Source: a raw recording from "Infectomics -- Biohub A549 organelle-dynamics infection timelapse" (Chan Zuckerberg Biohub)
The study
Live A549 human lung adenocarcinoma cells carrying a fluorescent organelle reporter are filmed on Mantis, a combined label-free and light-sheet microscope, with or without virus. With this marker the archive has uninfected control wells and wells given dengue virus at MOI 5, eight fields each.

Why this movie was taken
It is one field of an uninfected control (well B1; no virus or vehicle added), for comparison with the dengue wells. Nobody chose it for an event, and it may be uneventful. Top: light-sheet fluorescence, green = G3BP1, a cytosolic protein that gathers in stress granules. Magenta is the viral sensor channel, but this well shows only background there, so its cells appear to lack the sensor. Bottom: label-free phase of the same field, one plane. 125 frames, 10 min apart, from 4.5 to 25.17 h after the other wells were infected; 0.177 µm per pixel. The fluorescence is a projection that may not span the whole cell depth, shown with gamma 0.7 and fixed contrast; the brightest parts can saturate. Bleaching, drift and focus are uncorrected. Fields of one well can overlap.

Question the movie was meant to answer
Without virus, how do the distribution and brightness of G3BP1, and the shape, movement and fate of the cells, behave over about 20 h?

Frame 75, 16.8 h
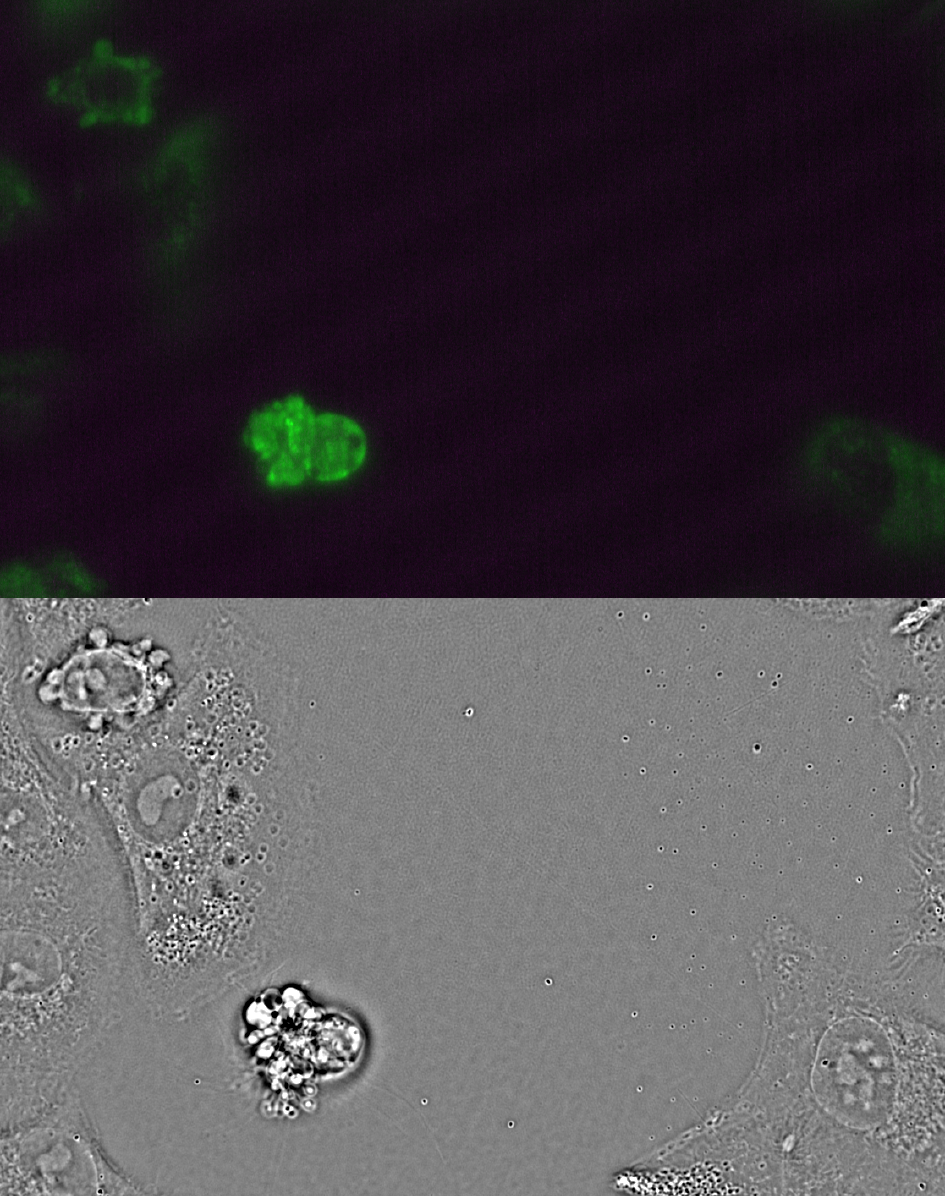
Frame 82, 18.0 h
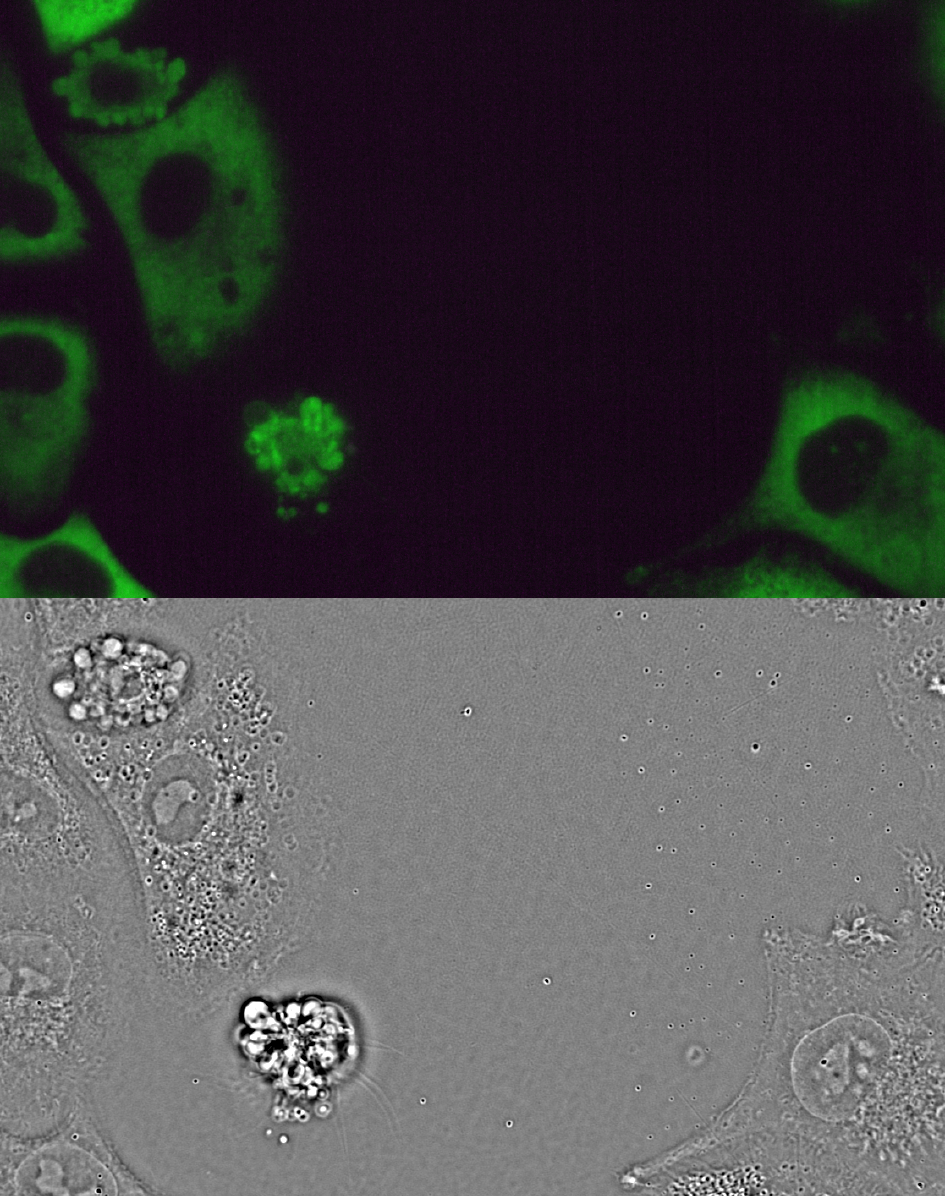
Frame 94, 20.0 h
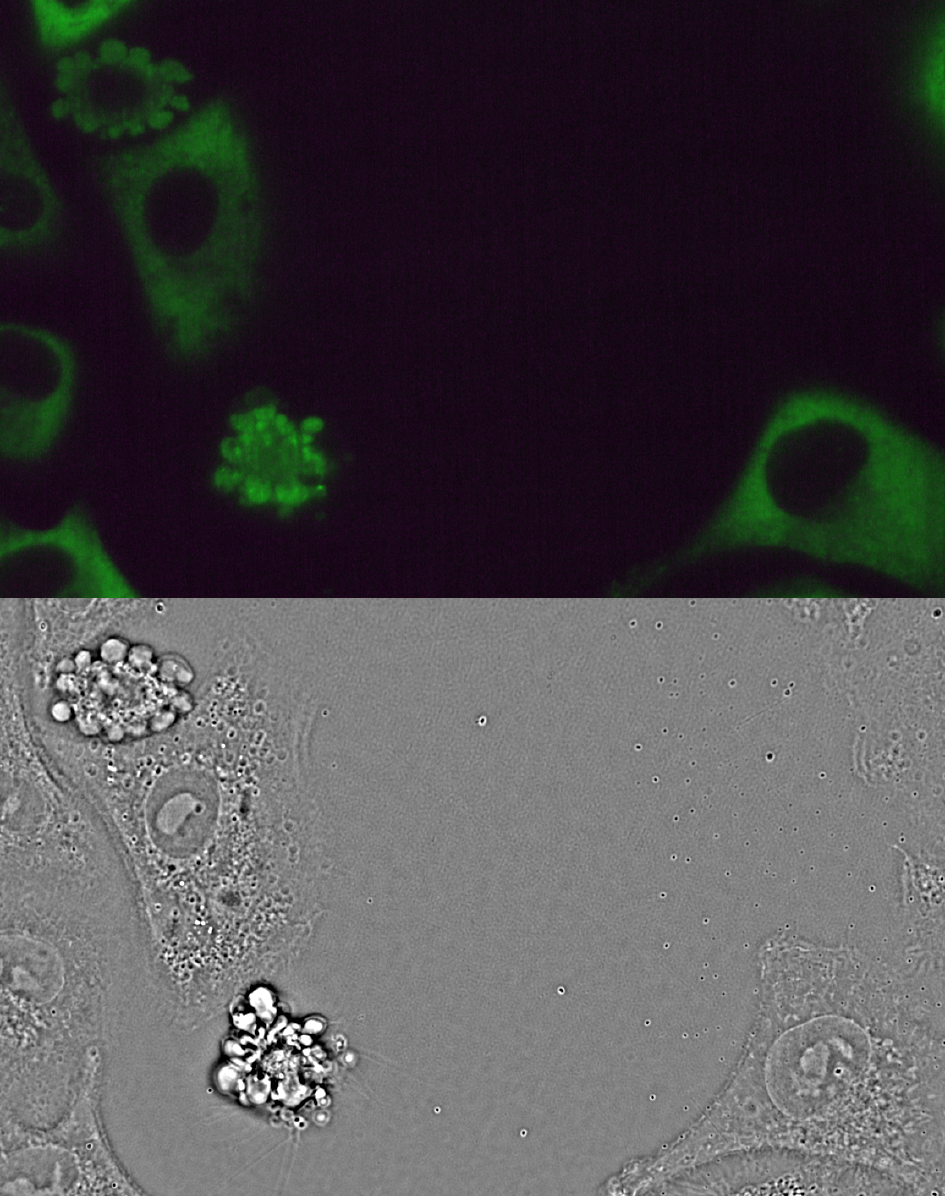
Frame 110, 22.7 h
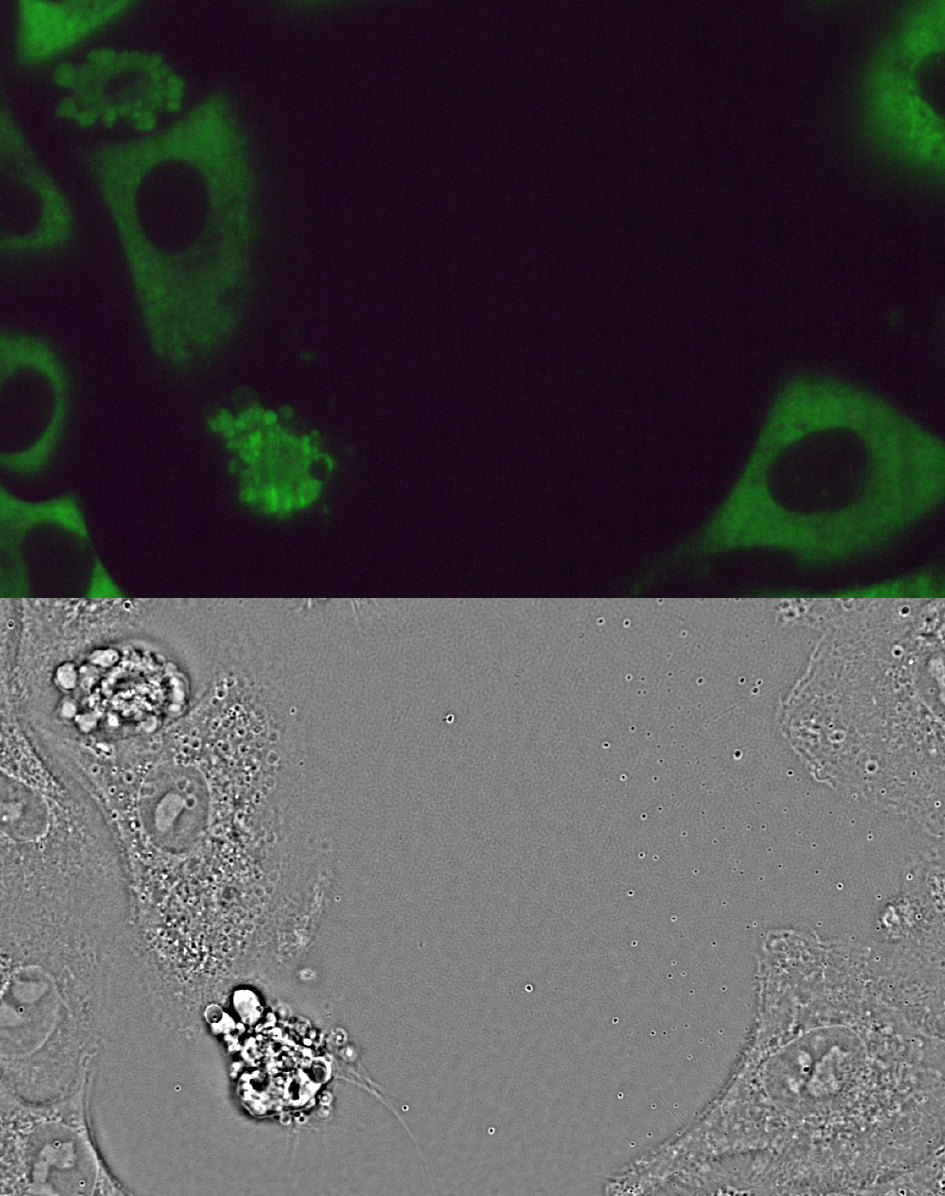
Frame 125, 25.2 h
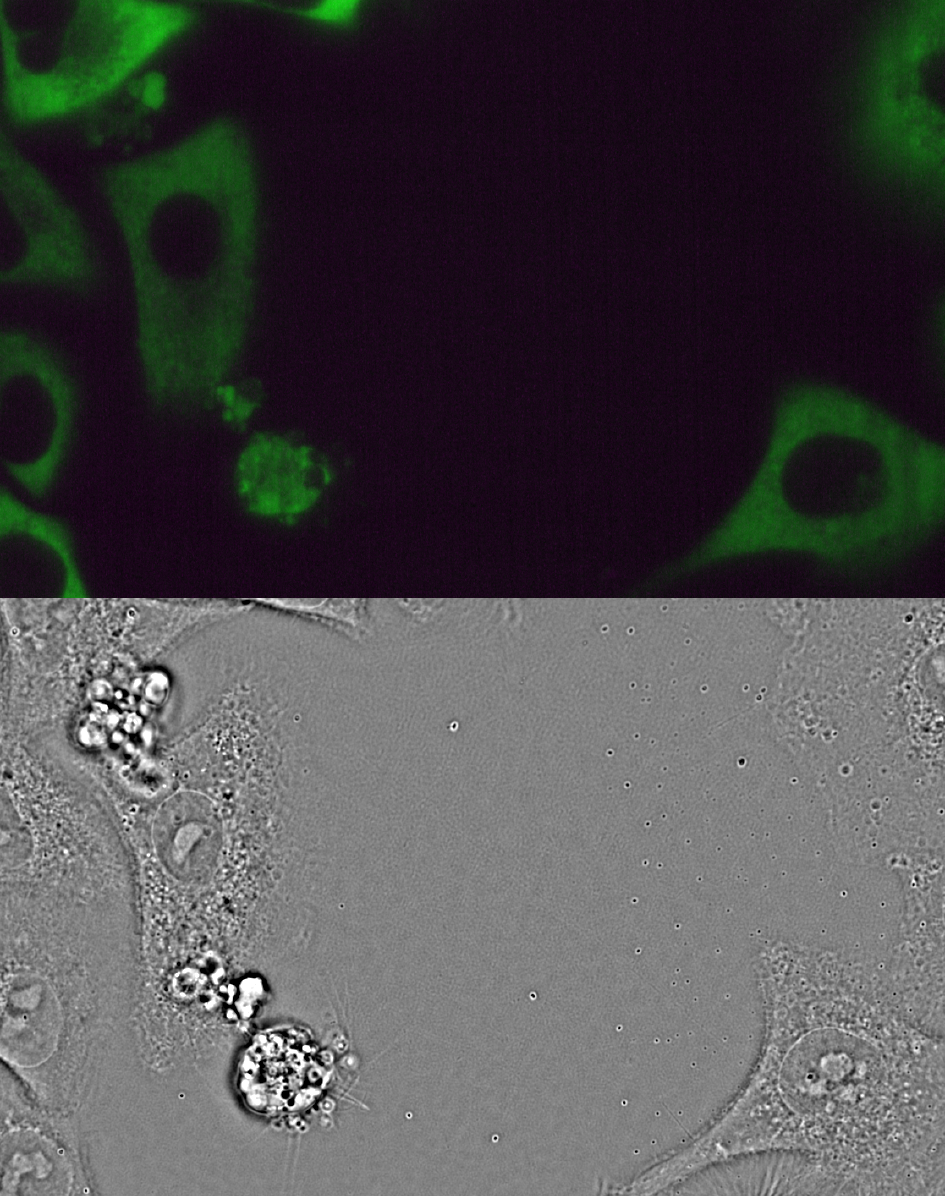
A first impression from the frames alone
About 20 h of blebbing ends in a switch, within about 10 minutes, to a smooth body nearly empty of G3BP1. This cell keeps a ring of blebs round a G3BP1-poor centre through 24.3 h. By 24.5 h the ring is gone, the body is smooth and thin-rimmed in phase with little G3BP1, and the remaining signal is in a side lobe. By 25.2 h it is a vesicle cluster. Ring blebbing needs working contraction, so simultaneous loss of the whole ring suggests a threshold event: caspase commitment, membrane permeabilisation, or one strong contraction that expelled the cytosol. A G3BP1-rich neighbour advances against the cell at the same time, so compression or extrusion is another possible trigger. The order (bleb loss and G3BP1 loss first, fragmentation after) is unusual enough to check. Part of the signal loss could be lifting out of the light sheet.

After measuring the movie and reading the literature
Long-blebbing cell abruptly sheds cytoplasm and falls apart
One uninfected lung cancer cell that had bubbled at its surface for 20 hours changed between two frames 10 minutes apart into a smooth body with its G3BP1 mostly in one side lobe and then broke up, much like a dying cell in another field, with no proof that the protein leaked out and no death marker imaged.

What cannot be tested comes first: no death marker, DNA stain, z-stack or faster frames exist here, so cause, mechanism and the nature of the body are inferred. The event is one cell, and the second long-blebbing cell in the movie does not show it (1 of 2).

The first reader's observation holds. A contracted cell carries blebs in all 46 pre-switch frames I viewed, up to 24.33 h. At 24.5 h nearly all are gone: a smooth thin-rimmed body sits beside a bilobed lobe rich in G3BP1. By 24.8-25.2 h it is a heap of vesicles. Neighbouring cells are continuous, so this is not a splice.

The "body nearly empty of G3BP1" is probably the nucleus with a thin skin of cytoplasm. The same cell showed a dark, thin-rimmed body with cytoplasm heaped to one side at frame 1 and at frames 96-103, then returned to a ring, and the area at the switch (153 µm²) is near its early nuclear hole (120-145 µm²). Against this, the hole just before the switch measured only 67-87 µm², the outline one frame later is 214 µm², and the low signal (17) equals haze in an empty gap (15), so it fits any empty compartment.

Lasting G3BP1 loss is not shown. The integrated signal goes 942, 649, 262, 485, 988, 423 over frames 120-125. Four of the last five values fall below the earlier range, but frame 124 regains 105% of frame 120. The projection may not span the cell, so movement in depth could produce much of the dip, and phase shows an out-of-focus halo at frame 122. It cannot produce the bleb loss and fragmentation seen in phase. Partial leakage remains possible.

The neighbour is a weak candidate trigger. Contact seems to begin about 80 min earlier and its edge moves faster after the collapse, though edge detection failed in some columns.

In another field of the same well a spread cell rounded, threw G3BP1 into lobes, left an empty thin-rimmed oval body and fragmented within about an hour. That form appears in 2 of at least 6 collapses viewed; those in the sensor-bearing control and the dengue movie lack a clear empty body. The 20 h prelude recurs in 0 of 4 other movies.

The best account is terminal, probably apoptotic disassembly. The nearest paper opened, PMC4490561, already describes blebbing ceasing before fragmentation and nuclear contents kept out of apoptotic bodies; contraction-driven blebbing and reversible blebbing are known. The record has no paper. What is left as new is the long prelude in one cell.

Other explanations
1. Membrane rupture with lasting G3BP1 loss by f122: about 15%. For: total falls to 28% of f120 at f122 and is 45% at f125. Against: 105% at f124 with brighter lobes. The rebound argues against loss of most of the protein but cannot exclude partial loss masked by better focus of the remainder, or by glare from the bright neighbour.
2. Lifting or tilting out of the light sheet alone: about 5%. For: halo beside the body in phase at f122, rebound at f124. Against: phase shows lost blebs and lasting fragmentation. As a contributor to the signal dip it is very likely.
3. Neighbour compression or extrusion as trigger (compatible with the main account): about 15%, untested. For: contact before the switch. Against: contact seems to precede it by about 80 min, and the edge moves faster after the collapse, as if filling space; in the B_1_000001 collapse no neighbour is seen pressing in fluorescence, though phase shows a thin edge beside that cell.
4. Reversible large-bleb shape of a live cell: about 10% for f121 itself. For: similar polarised shapes at f1 and f96-103 reverted. Against: fragmentation follows and no recovery is seen, but only 40 min are filmed.
5. Splice, drift or illumination artefact: under 3%.

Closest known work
Nearest opened: PMC4490561. Apoptotic disassembly proceeds from blebbing to protrusions to separation of bodies; in monocytes blebbing begins to cease before fragmentation, and nuclear contents are excluded from the bodies. Same: bleb cessation first, fragments after, cytoplasm sorted from nucleus. Differs: monocytes and T cells, induced or serum-free apoptosis with annexin V shown, string-like protrusions, no 20 h of blebbing. Left as new: only the long blebbing prelude in one A549 cell.
PMC8508646 (review, opened): ROCK cleavage, myosin hyperactivation, blebbing and apoptotic bodies; contraction helps destroy the nucleus. Differs: no G3BP1, no such time course.
PMC10329692 (opened): blebbing and shrinkage in neuronal lines are reversible before cytochrome c release. Same: blebbing is not itself the point of no return. Differs: ethanol-treated neuronal cells that recover.
Abstracts only: PMC6391022, bleb inflation redistributes material without volume change; PMC4522647, single large leader bleb in live confined cancer cells; PMC12401683 and PMC12697764, membrane rupture after apoptosis, relevant only if leakage were shown.

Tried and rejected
Automatic phase-texture segmentation merged the cell with its neighbours, so its totals were dropped for hand polygons. The fixed-window reference in a check drifted into a nucleus; its replacement still jumps in defocused frames (e.g. f75), so raw totals are used. The automatic nuclear-hole measure gives near 0 in some frames, including f121, where the hole opens to the edge; it cannot be compared directly with the hand ellipse. Script 11 failed (missing library). Total G3BP1 in the B_1_000001 death fell about 2390 to 1132 over f91-94, rose to 1942 at f96 and fell to about 800 by f104; fragments leave the window and move in depth, so it tests neither leakage nor conservation. The dengue death in B_2_000000 (f104-105) becomes a compact blebby ball, not an empty body, and the B_3_000000 collapses do not clearly show one.

